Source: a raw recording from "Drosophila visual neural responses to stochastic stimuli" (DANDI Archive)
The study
The authors altered ion channel expression in single cell types of the fruit fly's motion-detection circuit and asked how the timing of excitatory and inhibitory inputs relates to the speed tuning of the direction-selective T4 and T5 cells.

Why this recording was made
It is one of many, not chosen for what it shows, so it may be uneventful. It is from a control female Drosophila melanogaster with no manipulation listed (Mi1_GC6f); other recordings in the set are from flies with potassium channels altered in Mi1. Mi1 neurons, excitatory medulla inputs to T4, are imaged in the optic lobe of the living fly with GCaMP6f (brighter when calcium rises). One grey fluorescence panel; no structures are labelled. The session used visual stimuli, but what was shown during this clip, and when, is not stored. The clip is an excerpt (raw frames 4741-5520 of 10105), 4 raw frames averaged per movie frame, 195 frames over 0-59.69 s, about 0.31 s apart; times assume 13 Hz (a series header says 3 Hz, taken to be an error). Lightly smoothed, fixed contrast, enlarged 2x; scale not recorded. Stored frames appear already motion-corrected, which can leave black margins and jumps; bleaching is uncorrected. Horizontal stripes or uniform flicker are probably stray stimulus light. The picture may be rotated or mirrored.

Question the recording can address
Does the fluorescence of Mi1 neurons change over this minute in a control fly, and if so where and when?

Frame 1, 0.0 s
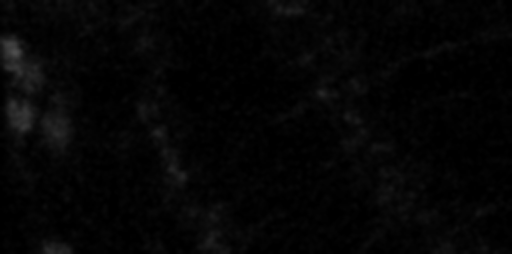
Mi1 neurons, the fly's columnar ON cells, are sitting at low resting calcium, with GCaMP6f only dimly fluorescent. Each medulla column holds one Mi1. Its cell body lies in the cortex outside the neuropil, and its single neurite runs inward, branching in layers M1, M5 and M9-M10.

From other work, photoreceptors drive L1, whose glutamate inhibits Mi1. When light rises, L1 hyperpolarizes and releases less glutamate, so Mi1 depolarizes, calcium enters and acetylcholine is released onto T4 dendrites in M10. This sign inversion is not one synapse alone: Mi1 loses its ON response when the glutamate-gated chloride channel GluClα is missing everywhere but keeps it when GluClα is removed only from the cell itself, and GABA receptors contribute [PMC6845231]. T4 compares Mi1's excitation with differently timed inputs from neighbouring columns to detect motion direction. Potassium channels help set how quickly Mi1 recovers, which is why the study alters them; this control fly shows the unmanipulated cell.

Here, the brightest signal comes from a cluster of rounded bodies at one edge, probably somata in the cortex. Two fainter, patchy bands cross the neuropil, probably layered arbors of neighbouring columns, though I cannot assign the layers. Thin oblique threads near the farther band are probably neurites. The brighter somata need not be more active, since they may simply hold more indicator. One frame gives no baseline, so only later changes can reveal responses.

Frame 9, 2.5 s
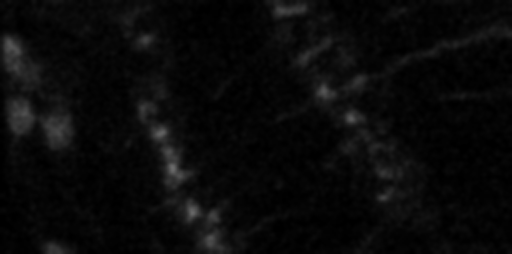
The Mi1 arbors have just taken in calcium, in many columns at once. From 0 to 2.2 s they only flickered near rest; then, within one frame step (about 0.3 s), GCaMP6f roughly doubled in patches along the outer band and in the threads running through and past the farther one, with a smaller gain in the inner band. The somata gained only a tenth or a fifth, which argues against a general gain in signal.

Faint stripes of stray light, probably from the display, appear across the empty tissue at 2.2 s, so the stimulus probably changed just before the cells responded. If that change brightened their view, it released these cells from L1's glutamatergic inhibition, and the near-simultaneous rise suggests that a wide stretch of visual field brightened together. In fly neurons generally, calcium channels and synapses lie mostly in the arbors, while the soma hangs off a thin neurite, so a weak somatic signal is expected.

Because the active threads continue inward beyond the farther band, the two bands are probably M1 and M5, with the neurites heading toward M9-M10, where Mi1 excites T4.

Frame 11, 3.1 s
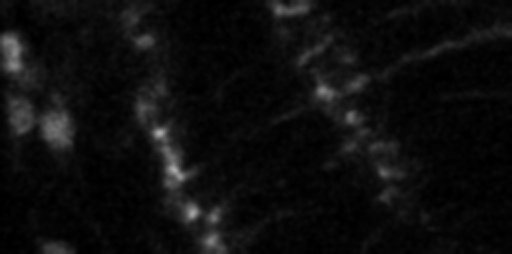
The Mi1 arbors are still gaining calcium, so entry has outpaced clearance for another 0.6 s. The outer band, nearer the somata, brightened step by step at the same foci seen at 2.5 s, to about three times its resting signal. The inner band and the long neurite beyond it climbed steadily alongside, so depolarization is probably shared along the whole cell rather than travelling slowly through it.

GCaMP6f normally rises within about a tenth of a second, so a climb this long probably reflects continued depolarization, or several light increments summing, rather than the indicator lagging behind one brief input.

The somata are now joining. The one nearest the neuropil has doubled its signal and the middle one has gained about a third, both slightly behind the arbors, so calcium could be rising as depolarization spreads along the thin neurite to the cell body. The cell at the tissue edge began brightening at 2.8 s and has also doubled. All three rise together with the arbors, so a shared response is likelier than movement.

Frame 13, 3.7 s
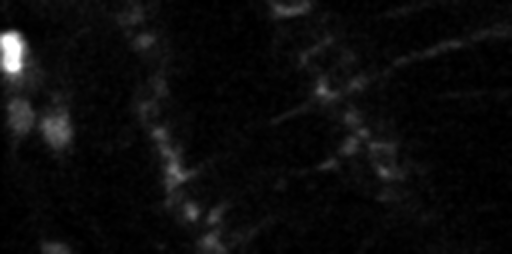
The Mi1 arbors are now clearing calcium, while one cell body in the cortex is filling with it. GCaMP6f fades along the outer band by 3.4 s and further by 3.7 s, while the inner band holds to 3.4 s before falling. The drive has probably weakened, letting pumps and exchangers outpace entry; fading over a few tenths of a second also fits this indicator's own decay.

The soma at the tissue edge brightens in two large steps until it saturates the display, keeping its two-lobed shape, while its neighbours stay near their own modest peaks. A focus shift would hardly raise it this much alone.

This cell started to rise at 2.8 s with the arbors, so the same input may have triggered it; what sets it apart is that its calcium keeps climbing, to more than five times rest, as they dim. That could be calcium influx or store release amplifying a shared response in this cell, perhaps a stressed one, or a non-Mi1 cell that also expresses the indicator. Its arbor cannot be traced here and the field border cuts through it, so I cannot tell whether its synapses take part.

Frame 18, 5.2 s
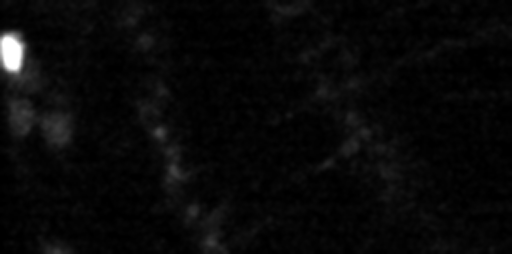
The Mi1 arbors have lost most of their calcium load, although the stray display stripes that appeared with the response are still present. GCaMP6f holds fairly steady to 4.3 s, then falls through 5.2 s. By then the inner band and the long neurite beyond it are nearly dark, while the outer band keeps faint foci somewhat above their level before 2.5 s. The striped stimulus state therefore outlasts the peak, and the cells probably adapt to it. In other work, Mi1 shown a 5 s flash likewise gives a transient that decays within 2 s to a plateau [PMC6845231], although the content of this stimulus is unknown.

The neighbouring somata dim as well, mostly after 4.3 s, consistent with somatic calcium falling along with the arbors. The soma at the tissue edge instead fills in between its two lobes and stays saturated, so its calcium is probably sustained, though clipping hides its true peak. Opposite changes in the same field argue against a uniform loss of light.

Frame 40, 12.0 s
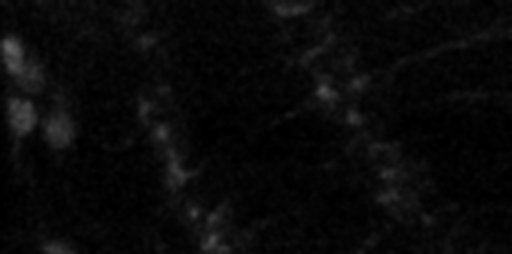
The bright cell at the tissue edge is now clearing its calcium load. Its GCaMP6f signal is still clipped at 6.5 s, comes off saturation by 7.4 s, and falls ever more slowly, with a time constant of about a second, until 12.0 s, when it is only slightly brighter than its neighbours. A soma has little membrane for its volume, so pumps and exchangers probably need seconds to empty it. The recovery argues against a dying cell. What amplified the event is still unknown.

The Mi1 arbors follow a different course. The outer band holds a plateau, with a brief flicker at 7.1 s, and then loses it to reach its lowest level around 8.6 s. That loss coincides with the end of the stray display stripes at about 7.4 s, while the middle soma does not change. The plateau was therefore probably kept up by the stimulus and dropped when it switched.

Both bands then regain some signal by 10.8 s and more at 12.0 s, when the neurites beyond are visible again. The stray light now flickers irregularly as a whole, so small light increments may be reaching many columns, but the middle soma brightens slightly too and a small focus change could contribute.

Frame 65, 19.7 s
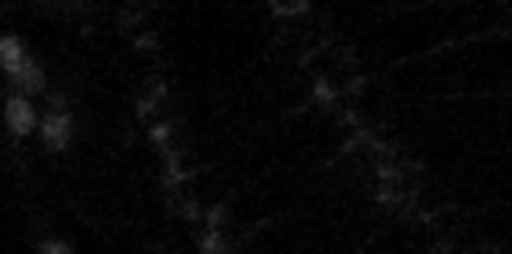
The Mi1 arbors go through a second calcium rise and then clear it. After the small gain at 12.0 s subsides, GCaMP6f jumps at 12.6 s along the outer band, at the same foci as at 2.5-3.1 s. It peaks near 13.2 s, sags, peaks again at 14.5 s and is mostly lost by 15.7 s. The inner band rises in the same step but to only about two thirds of its first peak, and is nearly dark at 16.0-17.2 s. The long neurite beyond it brightens and fades with this episode.

The stray display stripes return at about 12.3 s, just before this onset, as they did before the first. A change in the stimulus is therefore the likeliest driver. The stripes last to about 17.2 s, so calcium again falls while they persist, as expected from adaptation.

The soma nearest the neuropil brightens with the arbors while its neighbour does not, so depolarization probably invades that cell body. The edge cell gains only slightly.

By 19.7 s, with the stripes gone, the inner band has regained some signal while the outer band stays dim. The balance of calcium between the two layers may therefore depend on the stimulus.

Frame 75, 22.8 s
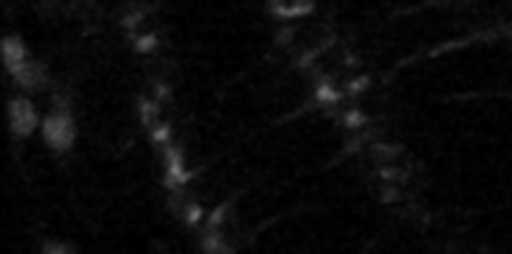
The Mi1 arbors take up calcium abruptly for a third time. GCaMP6f only flickers to 22.2 s, then starts up at 22.5 s and by 22.8 s has risen along most of the outer band, at a few foci in the inner band and in the neurites beyond it. Both layers brighten within the same 0.6 s, as expected if one depolarization spreads along each neurite. The stretch of inner band that stays dim may belong to columns receiving less drive, or to arbors cut differently by the focal plane.

The soma nearest the neuropil brightens again while its neighbours hold steady, which supports depolarization reaching that cell body and argues against a general gain in light.

Onsets near 2.5, 12.6 and 22.5 s are about 10 s apart, and each comes within about 0.3 s of the return of the stray display stripes. A repeating stimulus switch is therefore the likely driver, although the stripes do not say what the fly was shown. The inner band was relatively brighter than usual in the unstriped interval just before, so the layer difference at 19.7 s may belong to that stimulus state.

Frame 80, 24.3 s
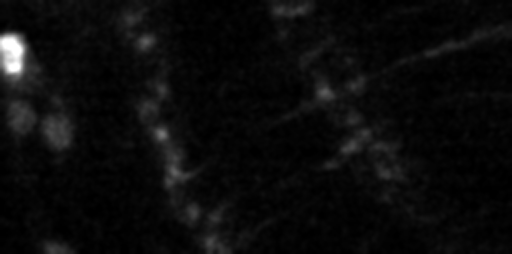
The cell at the tissue edge is loading calcium a second time, just as the Mi1 arbors start to clear theirs. GCaMP6f in the arbors stays high to 23.4 s, then fades in both bands, although a few inner-band foci persist. The soma nearest the neuropil peaks with them and dims, so it follows its circuit's drive.

The edge soma begins to brighten at 23.1 s, during the arbor rise, pauses around 24.0 s and then jumps to clipping by 24.3 s. That acceleration suggests a self-amplifying step, perhaps voltage-gated entry or store release. Its surge again trails an arbor rise, by about one and a half seconds, so circuit input may trigger it. However, only a slight gain accompanied the 13 s rise, so amplification is not assured.

The signal first grows as a rim around a dimmer centre, probably cytoplasm around a nucleus that largely excludes the indicator. A similar pattern may explain the two lobes seen during the first surge.

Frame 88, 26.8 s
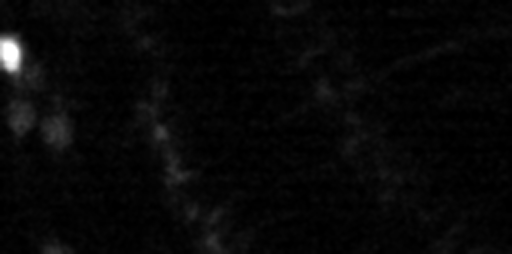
The Mi1 arbors finish clearing their third calcium load, more slowly than the onset and not in a straight decline. The lower part of the inner band regains signal at 24.6 s, so the fade reported by 24.3 s was only partial; from 25.2 s GCaMP6f falls in both bands and in the long neurite. By 26.8 s the inner band is nearly dark while the outer keeps faint foci, as at 5.2 s. The stray display stripes are still present, so these foci probably are a small plateau that the stimulus sustains after the cells have adapted, although extra indicator there may add to it.

The edge cell fills in across its dim centre by 24.6 s, then starts to recover: its clipped area shrinks from about 25.2 s, its lower end coming off saturation first while its core stays bright. Indicator therefore probably does occupy the centre, contrary to my nuclear-exclusion reading at 24.3 s. Calcium may enter at the membrane, reach the nucleus slightly later and leave it more slowly, though clipping and blur limit that inference.

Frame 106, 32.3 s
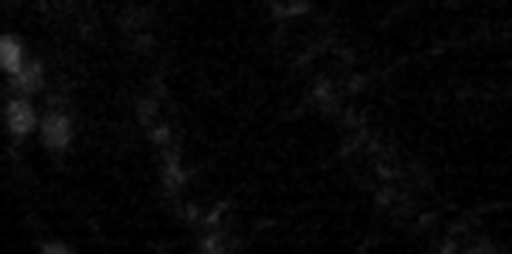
The edge cell is emptying its second calcium load much as it emptied the first. Its GCaMP6f signal is clipped only in a small core at 27.7 s and has left saturation by 28.0 s. It then falls ever more slowly, until by 32.3 s the cell only slightly outshines its neighbours. Both surges took about 3.4 s to leave saturation and several more seconds to approach rest, so the cell probably took on similar loads and cleared them with the same pumps and exchangers. This repeatability fits a recurrent event better than progressive damage.

Meanwhile, the outer arbors lose the plateau they held to 27.4 s, dropping by about half to one of their lowest levels by 28.3 s, just as the stray display stripes end. The middle soma does not change, so focus is an unlikely cause; the switch probably withdrew drive or restored inhibition.

The Mi1 arbors then take up a little calcium around 29.5 s: both bands brighten, together with neurites beyond the inner one, and fade within about a second. The somata change little, so the drive was weaker or briefer, perhaps one of the irregular light increments in this unstriped interval, although a small focus change could contribute.

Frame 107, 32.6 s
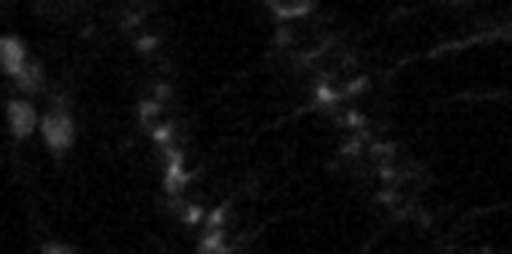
The Mi1 arbors take in calcium abruptly in many columns, their fourth strong rise. Within one 0.3 s step, GCaMP6f more than doubles at the familiar foci along the outer band, and brightens at scattered foci in the inner band and in the long neurites beyond it. A thin process also lights up between the bands and meets a bright inner-band focus, which supports the idea that these layers are arbors strung along the same inward-running neurites. Depolarization probably reaches both layers faster than one frame can resolve.

Strong onsets near 2.5, 12.6, 22.5 and now 32.6 s are about 10 s apart, and the stray display stripes return with each; the weak 29.5 s rise fell in the unstriped interval and was probably a separate, smaller input. A repeating change in the stimulus is the likeliest driver, and release from L1's inhibition the likeliest route if that change brightens the scene.

The soma nearest the neuropil brightens by about half. The edge cell has gained only a fifth and is not surging.

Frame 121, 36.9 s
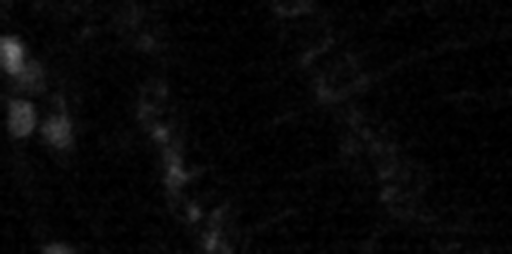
The Mi1 arbors fill further and then clear their fourth calcium load. GCaMP6f peaks in both bands and the long neurites around 33.2 s, stays high at 34.2 s, then drops by 34.5 s and more slowly to a low plateau at 36.9 s. The stray display stripes continue to the end of this stretch, so the fall again looks like adaptation within one stimulus state. Lower inner-band foci outlast the rest at 34.8 s, so columns may lose their drive at different times.

The soma nearest the neuropil rises and falls with the arbors. The middle soma, which I had thought nearly unresponsive, gains about 60% and peaks later, near 34.2 s. The edge cell rises with the arbors, peaks at 33.8 s at about two and a half times its starting level, and then declines slowly. Because the three somata follow different courses, one focus shift cannot explain them all.

This edge-cell rise is smaller than the two surges and does not clip. Its size therefore varies, and I leaned too hard at 32.3 s on similar loads. It has now gained signal with every strong arbor rise, though only slightly in the second, so shared or circuit input looks likelier, with the cell's own calcium entry or store release perhaps amplifying it unequally.

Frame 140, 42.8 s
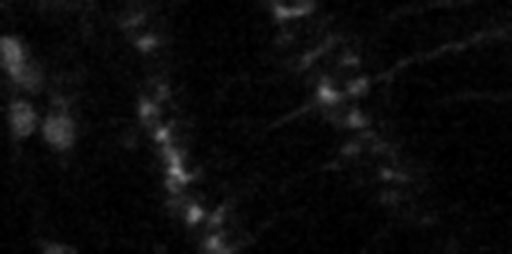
The Mi1 arbors take up calcium sharply for a fifth time, after resting, rising weakly and resting again. GCaMP6f keeps falling to 37.8 s, as the stray display stripes end, climbs in both bands to a peak at 40.3 s and is low again at 41.8 s. By 42.8 s, with the stripes back, it is strong along the outer band, at inner-band foci and in the long neurites. Five strong rises about 10 s apart, each with the same change in stray light, make a repeating stimulus likelier still.

The weak rise falls in the unstriped interval, as at 29.5 s. There the stray light flickers irregularly, and it brightens at 40.0 s, one frame before the arbors peak, so Mi1 is probably answering individual light increments. Part of the inner band is more active in the weak rise than at the onset of the strong one, so the two may favour different columns. However, the middle soma gains about a third at 40.3 s, so somatic calcium or some focus change is involved as well.

The soma nearest the neuropil brightens with the strong rise. The edge cell had dimmed toward its neighbours and has begun to gain again.

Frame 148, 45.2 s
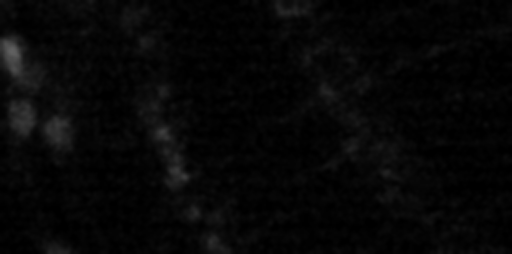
The Mi1 arbors hold their fifth calcium load for about a second, then clear it quickly at first and more slowly afterward. GCaMP6f stays high in both bands and the long neurites through 43.7 s, drops sharply by 44.0 s, and by 45.2 s has nearly gone from the inner band, leaving faint outer-band foci. The stray display stripes persist throughout, so the drop does not mark the end of this stimulus state. Adaptation upstream or in Mi1 is the likelier cause, with potassium channels probably helping it repolarize, although a change of pattern within the striped state could look similar.

The soma nearest the neuropil peaks around 43.4 s and dims with the arbors, while the middle soma gains about a fifth.

The edge cell nearly doubles its signal by 43.4 s, in step with the arbors, and then holds most of that gain to 44.9 s. It thus responds each time but without the runaway loading of the first and third rises, so amplification in this cell varies more than its input does.

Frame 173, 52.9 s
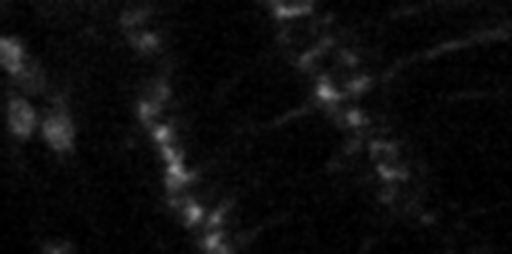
The Mi1 arbors take up calcium for a sixth time, after a late rebound and then some of their lowest levels yet. The outer band first regains signal at 45.5-46.2 s, with little gain in the inner band, and the edge cell rises with it by about two thirds, peaking at 45.8 s. A second, smaller drive within the striped stimulus state probably reached them.

GCaMP6f lingers in the outer band to 47.7 s, then sinks by 48.3 s as the stray display stripes end. It recovers weakly in both bands at 49.5-50.5 s, while the stray light flickers irregularly, and is low again at 51.7 s. With the stripes back, it is strong by 52.6-52.9 s along the outer band, at inner-band foci and in the long neurites. A weak rise has now come in this unstriped interval three times, favouring one repeating stimulus sequence.

The outer foci fall by about 40% when the stripes end while the middle soma stays steady, as they did at 27-28 s, so the plateau is calcium that the stimulus sustains. The switch may darken the view, so that L1 releases more glutamate and inhibits Mi1, but its content is unknown.

The soma nearest the neuropil brightens with the arbors. The edge cell, quiet since its rebound, has begun to gain again.

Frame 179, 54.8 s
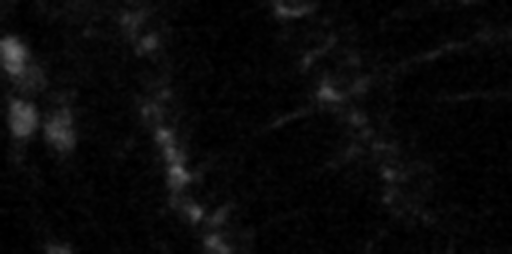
The Mi1 arbors hold their sixth calcium load for about a second and then clear it in steps. GCaMP6f peaks in both bands around 53.2 s and stays high to 53.8 s. Both bands and the long neurite weaken at 54.2 s; the outer band regains a little at 54.5 s before falling again by 54.8 s, when its foci are still well above their 51.7 s level. Drive probably wanes in stages here, so the single sharp drop at 44.0 s is not a constant feature. The stray display stripes continue, which again fits adaptation better than the end of the stimulus.

The inner band falls proportionally further than the outer, as in several earlier episodes. Its arbors may adapt or clear calcium more completely in this stimulus state, although a dimmer signal would also disappear sooner.

The soma nearest the neuropil peaks at about 53.2 s and dims before much of the outer band. The middle soma gains about 60% and peaks later, near 53.8 s, as it did in the fourth rise. The edge cell also peaks at 53.8 s, at about 1.7 times its starting level, then slowly declines, so it responds again without surging to saturation.

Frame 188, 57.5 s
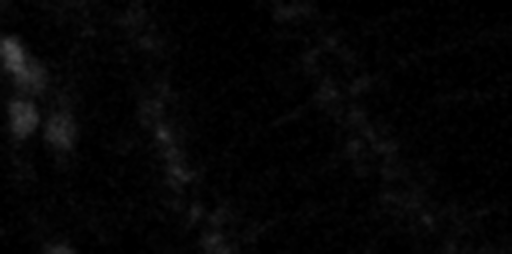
The Mi1 arbors now lose most of their sixth calcium load, and then the plateau that follows it. GCaMP6f holds along the outer band to 55.4 s, while the inner band fades; both bands and the long neurite then drop within one frame step by 55.7 s. Strong drive to the outer arbors probably lasted longer this time, almost three seconds. The stray display stripes are still present, so this step is not the end of the stimulus state; adaptation, helped by Mi1's own potassium currents, or a change within the stimulus could cause it.

Outer-band calcium then levels off to 57.2 s before sinking close to rest at 57.5 s, exactly as the stripes disappear. The soma levels barely change in that final step, so it is probably not a loss of focus or light. As at 27-28 and 47-48 s, the switch of stimulus appears to withdraw the sustained calcium, perhaps because a darker view lets L1 release more glutamate.

The middle soma and the edge cell have dimmed gradually back toward rest. The edge cell has responded to every strong rise but surged to saturation after only two of six, so network drive is evidently not sufficient to trigger a full surge.

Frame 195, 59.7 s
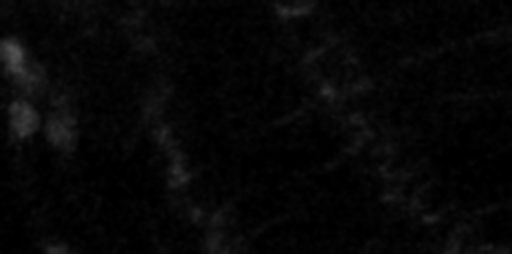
The Mi1 arbors take up a modest calcium load and have begun to clear it as the clip ends. From near rest at 57.5-57.8 s, GCaMP6f builds over about a second along the outer band, at inner-band foci and in the neurites beyond, peaks near 58.8-59.1 s and then fades. The middle soma gains about a fifth and the others little, so drive is probably weaker or briefer than in the strong rises, although a slight focus shift could sharpen the neurites.

This is the fourth clear weak rise, about 6 s after the last strong onset. That is slightly earlier than the previous weak rises, but like them it falls in the unstriped interval, when the stray light flickers irregularly. It therefore supports small light increments within this stimulus state rather than one precisely timed component. The next strong rise, expected near 63 s, falls outside the clip.

By 59.7 s the outer band is almost back to its starting level while the inner band retains signal. The inner band is relatively brighter in the unstriped intervals than late in the striped ones, so the layer balance probably depends on the stimulus rather than on a fixed clearance rate. The edge cell stays quiet.

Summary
Mi1 neurons carry the ON signal through the medulla. From other work, brightening silences L1's glutamatergic inhibition, so Mi1 depolarizes, takes in calcium and excites T4; GABAergic inputs share in this inversion [PMC6845231]. Here the Mi1 arbors cycled between low calcium and six strong rises, with onsets near 2.5, 12.6, 22.5, 32.6, 42.8 and 52.6 s. Many columns in both bands (probably M1 and M5) and the inward neurites brightened within a frame or two. The outer band roughly tripled its signal, except in the weaker second rise. Calcium stayed high for one to two seconds, then fell to a low plateau in the outer band. Weaker rises came near 29.5, 40.3, 50 and 59 s.

Faint stray-light stripes, probably from the display, came and went with this cycle: about 5 s on and 5 s off. Each strong rise began within about 0.3 s of their return. The transients faded while the stripes persisted, and the outer plateau dropped when they ended. A repeating stimulus therefore probably drove the cells, and adaptation rather than stimulus offset ended each transient.

The soma nearest the neuropil followed the arbors in all six rises. Its middle neighbour responded later and less evenly, by up to 60%. The cell at the tissue edge rose with every strong response, slightly in the second, but surged to clipping only at about 3.7 and 24.3 s, then took several seconds to recover.

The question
Yes, Mi1 fluorescence changes in this control fly, and the movie shows where and when clearly. Arbor GCaMP6f rises at recurring foci in both bands and in the neurites at the six strong times, with weaker rises between. The 2.5, 22.8, 32.6 and 42.8 s frames show abrupt onsets; 26.8, 36.9 and 45.2 s show recovery. The largest change is in the edge cell, still clipped at 26.8 s but dim at 0, 12.0 and 59.7 s.

The cause is answered in part. The stray stripes tie the strong rises to a change of stimulus, but they do not reveal what was shown. Other control flies also vary at about 10 s intervals, but in two of them the arbors did not step up together when the stripes returned, so the response probably depends on the columns or the stimulus. The intervals rest on the assumed 13 Hz, and small focus shifts limit confidence in the weak rises.

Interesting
First, the edge cell amplified its response unequally, from a slight gain to more than fivefold, and cleared it with a time constant of one to two seconds. It could be an Mi1 with unusual calcium entry or store release, a stressed cell, or another cell type expressing the indicator. I am sure of the surges and fairly confident that they start with the circuit's response. Tracing its neurite, counting surges across stimulus repeats and blocking store release would test this.

Second, neighbouring somata differ: one follows the arbors promptly, another later and only in some rises. Depolarization may invade cell bodies unequally, or their columns may receive different drive. I am moderately confident. Volumetric imaging of sparsely labelled cells, or voltage imaging, could decide.

Third, the outer band kept a plateau while the stripes lasted and lost it when they ended, most clearly near 28, 48 and 57.5 s, while the middle soma held steady. A transient that decays to a plateau within about 2 s is known for Mi1 during 5 s flashes [PMC6845231]. I am confident of the timing, less so that darkness is the cause. Logged light steps would test it, combined with blocking glutamate- and GABA-gated chloride channels, since removing GluClα from the responding cell alone leaves its ON response [PMC6845231].

